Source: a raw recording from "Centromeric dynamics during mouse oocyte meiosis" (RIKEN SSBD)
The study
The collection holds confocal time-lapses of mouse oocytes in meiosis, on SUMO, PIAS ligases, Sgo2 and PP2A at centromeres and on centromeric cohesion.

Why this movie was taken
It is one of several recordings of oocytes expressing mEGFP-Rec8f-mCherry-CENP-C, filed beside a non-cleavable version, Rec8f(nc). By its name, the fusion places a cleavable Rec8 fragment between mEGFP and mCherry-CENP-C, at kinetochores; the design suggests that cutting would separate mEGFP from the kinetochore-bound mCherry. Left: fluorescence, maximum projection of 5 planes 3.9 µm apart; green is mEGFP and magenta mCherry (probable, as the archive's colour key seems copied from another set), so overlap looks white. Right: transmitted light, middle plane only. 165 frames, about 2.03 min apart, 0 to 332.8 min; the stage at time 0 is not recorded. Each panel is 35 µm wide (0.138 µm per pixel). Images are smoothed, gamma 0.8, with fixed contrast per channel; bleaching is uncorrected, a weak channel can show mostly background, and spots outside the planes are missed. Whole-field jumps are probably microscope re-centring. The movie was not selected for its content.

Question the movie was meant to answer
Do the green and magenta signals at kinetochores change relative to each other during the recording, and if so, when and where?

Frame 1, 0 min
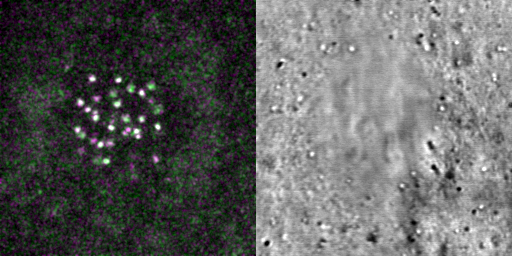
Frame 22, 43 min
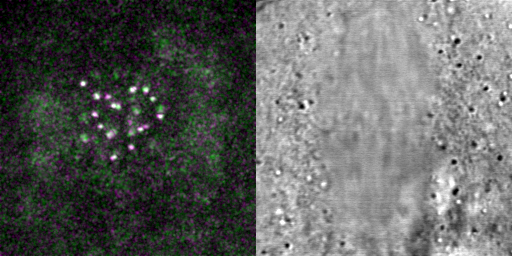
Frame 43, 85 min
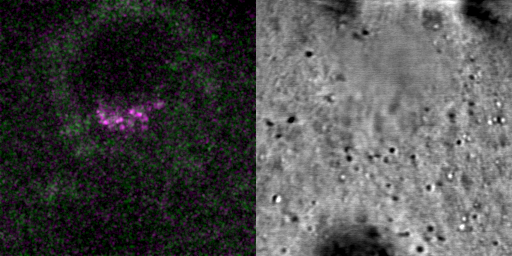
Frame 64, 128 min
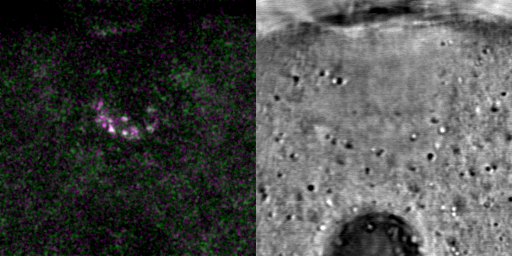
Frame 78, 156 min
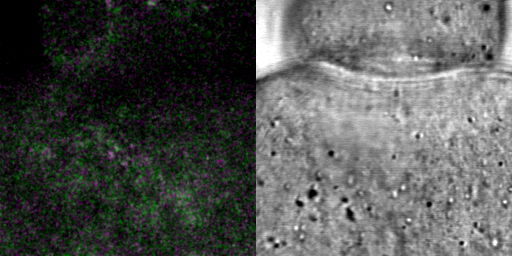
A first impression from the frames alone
Kinetochore-anchored Rec8 sensor is only about half cut when homologues part, and cutting runs about ten minutes longer. Frames: mEGFP begins to fall at 67 min as the kinetochore cloud stretches, is about half of mCherry at 69-71 min when the two sets are already 13-18 µm apart, and reaches its minimum near 80 min; mCherry is held. Known: separase must cut arm Rec8 before homologues part, while Sgo2-PP2A shields centromeric Rec8. Inference: a Rec8 fragment beside the protected centromere is accessible to separase, so protection may act on the substrate locally rather than exclude the enzyme from the kinetochore. The lag could mean partial or delayed protection, a fragment that is a poorer substrate than arm cohesin, or that anaphase needs only part of the total separase output.

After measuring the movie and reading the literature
Kinetochore Rec8 reporter is cut throughout anaphase I
In both mouse eggs seen dividing with a cuttable piece of the cohesin protein Rec8 at their kinetochores, the piece was only partly cut when the paired chromosomes had come apart and went on being cut for roughly 6 to 16 minutes, while in two eggs with a version designed to resist cutting it was not lost.

What cannot be settled comes first: no movie here has an arm-anchored sensor, altered Sgo2-PP2A or absent separase, so enzyme and protection mechanism are untested.

When homologous chromosomes part in meiosis I, separase cuts Rec8 on the arms while centromeric Rec8 is shielded (established). This movie follows a Rec8 fragment between an outer mEGFP and a mCherry-CENP-C anchor at kinetochores, so cutting should remove green and leave magenta.

The observation holds in 2 of 2 cleavable oocytes that divided. In the main movie the green-to-magenta ratio averages 0.93 for the first 63 min. It is 0.76 at 67 min as the kinetochore cloud stretches, 0.51 at 69 min with the sets 14 µm apart, and about 0.25 by 83-95 min. In L2 it falls from 1.02 to 0.67 at 15 µm and to 0.41 and 0.34 six and eight minutes later. Above the fitted floor, 40% and 44% of the cuttable signal remain at first clear separation; by raw ratio, 55% and 66%. Magenta itself dims by about a quarter in the main movie.

Two of two non-cleavable oocytes segregate with pooled ratios of 0.77-0.93. Single control frames dip to 0.66-0.68, one control dims by half in both channels, and the other lacks three frames just after separation. None shows the sustained fall. Two undivided cleavable oocytes do not lose green, and one drifts up.

Could the processing have made it? The maximum projection of five sparse planes, smoothing and fixed contrast can raise the background, clip bright spots and distort the floor. They also act on the controls, which keep their ratio, and green and magenta peaks coincide. They may explain why cortical and inner sets differ in opposite directions in the two oocytes, which I do not interpret.

Cutting at the Rec8 site is therefore clear. That a fragment on CENP-C can be reached by the protease is shown in two oocytes. That protection acts on the substrate is compatible but untested, and the lag needs no protection: a pool with a half-time of 2.5-4.7 min is bound to be partly intact when the last arm links fail. Onset is too noisy in the main movie to exclude a short delay.

Nearest in print, PMC8629431 reports that endogenous kinetochore-proximal REC8 is cut after arm REC8, fully gone only after telophase I, with SGOL2 delaying it. Chromatin-anchored sensors in oocytes (PMC12017502) and site-dependent timing in HeLa cells (PMC4191886) are known. The probable source paper could not be opened; the 'FigS4A' name suggests it shows the cleavage. What may be new is only the two-minute kinetics at kinetochores relative to separation, from two oocytes.

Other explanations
1. Kinetochore-specific partial or delayed protection by Sgo2-PP2A. For: endogenous CEN REC8 is protected at anaphase I onset and gone only after telophase I (PMC8629431). Against: no plateau is seen in L2 before loss, but 2 min sampling and noise in main cannot exclude a short delay. About 20%; untested.
2. The fragment is a poorer substrate than cohesin-bound Rec8. Untested; compatible with the main explanation. About 25% as a contributor.
3. Bleaching, focus, projection, motion between channels, display clipping. Against: ratio flat before anaphase in main, not falling in undivided oocytes, and kept in non-cleavable oocytes; green peak offset from magenta is 0,0. Under 3% for the main drop; they may shape the floor and the differences between sets.
4. Cutting-independent loss of mEGFP (unfolding, pH). Against: absent in 2 of 2 non-cleavable oocytes. Under 5%.
5. The floor is uncut sensor, newly loaded sensor or background. Not resolved.

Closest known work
Nearest: PMC8629431 (passages opened). In mouse oocytes endogenous arm REC8 disappears soon after anaphase I onset; kinetochore-proximal CEN REC8 persists and only fully disappears after telophase I, SGOL2 merely delaying its cleavage. Same: Rec8 at the kinetochore region is cut, later than homologue parting. Differs: endogenous cohesin on spreads, not a live sensor. Left as new: about 2 min kinetics of a CENP-C-anchored fragment against separation, in 2 oocytes.
PMC12017502 (passages opened): live H2B-anchored Scc1 and Rec8 sensors in mouse oocytes, same timing as each other, 10 min sampling. Same two-colour loss; chromatin, not kinetochore.
PMC12436617 (passages opened): H2B Scc1 sensor in wild-type, separase-null and securin-null oocytes, 20 min sampling; says centromeric Rec8 is cleaved in late anaphase I.
PMC4191886 (passages opened): HeLa centrosome sensors cut 6-12 min before anaphase, chromatin sensor 0-6 min before.
PMC9656630 (passages opened): review; Rec8 sensor cleavage in oocytes needs S482 phosphorylation.
PMC8013787 (passages opened): protection background; the passages returned described no sensor.

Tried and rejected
Channel offset during rapid movement (0,0). Bleaching: the ratio does not fall in undivided cleavable oocytes; it drifts up in L7 (about 0.8 to about 0.95) and varies 0.74-1.00 in L9. A consistent difference between cortical and inner sets: opposite in the two oocytes, so not claimed; my earlier statement that L2 changes sign between frames was wrong. A precise stop time: fit to 90% is 16 min in main (7.6-22.9) and 8 min in L2 (5.3-12.9), so 'about ten minutes' is an order of magnitude. Precise onset in main: frames 33-34 lie near the pre-anaphase noise.

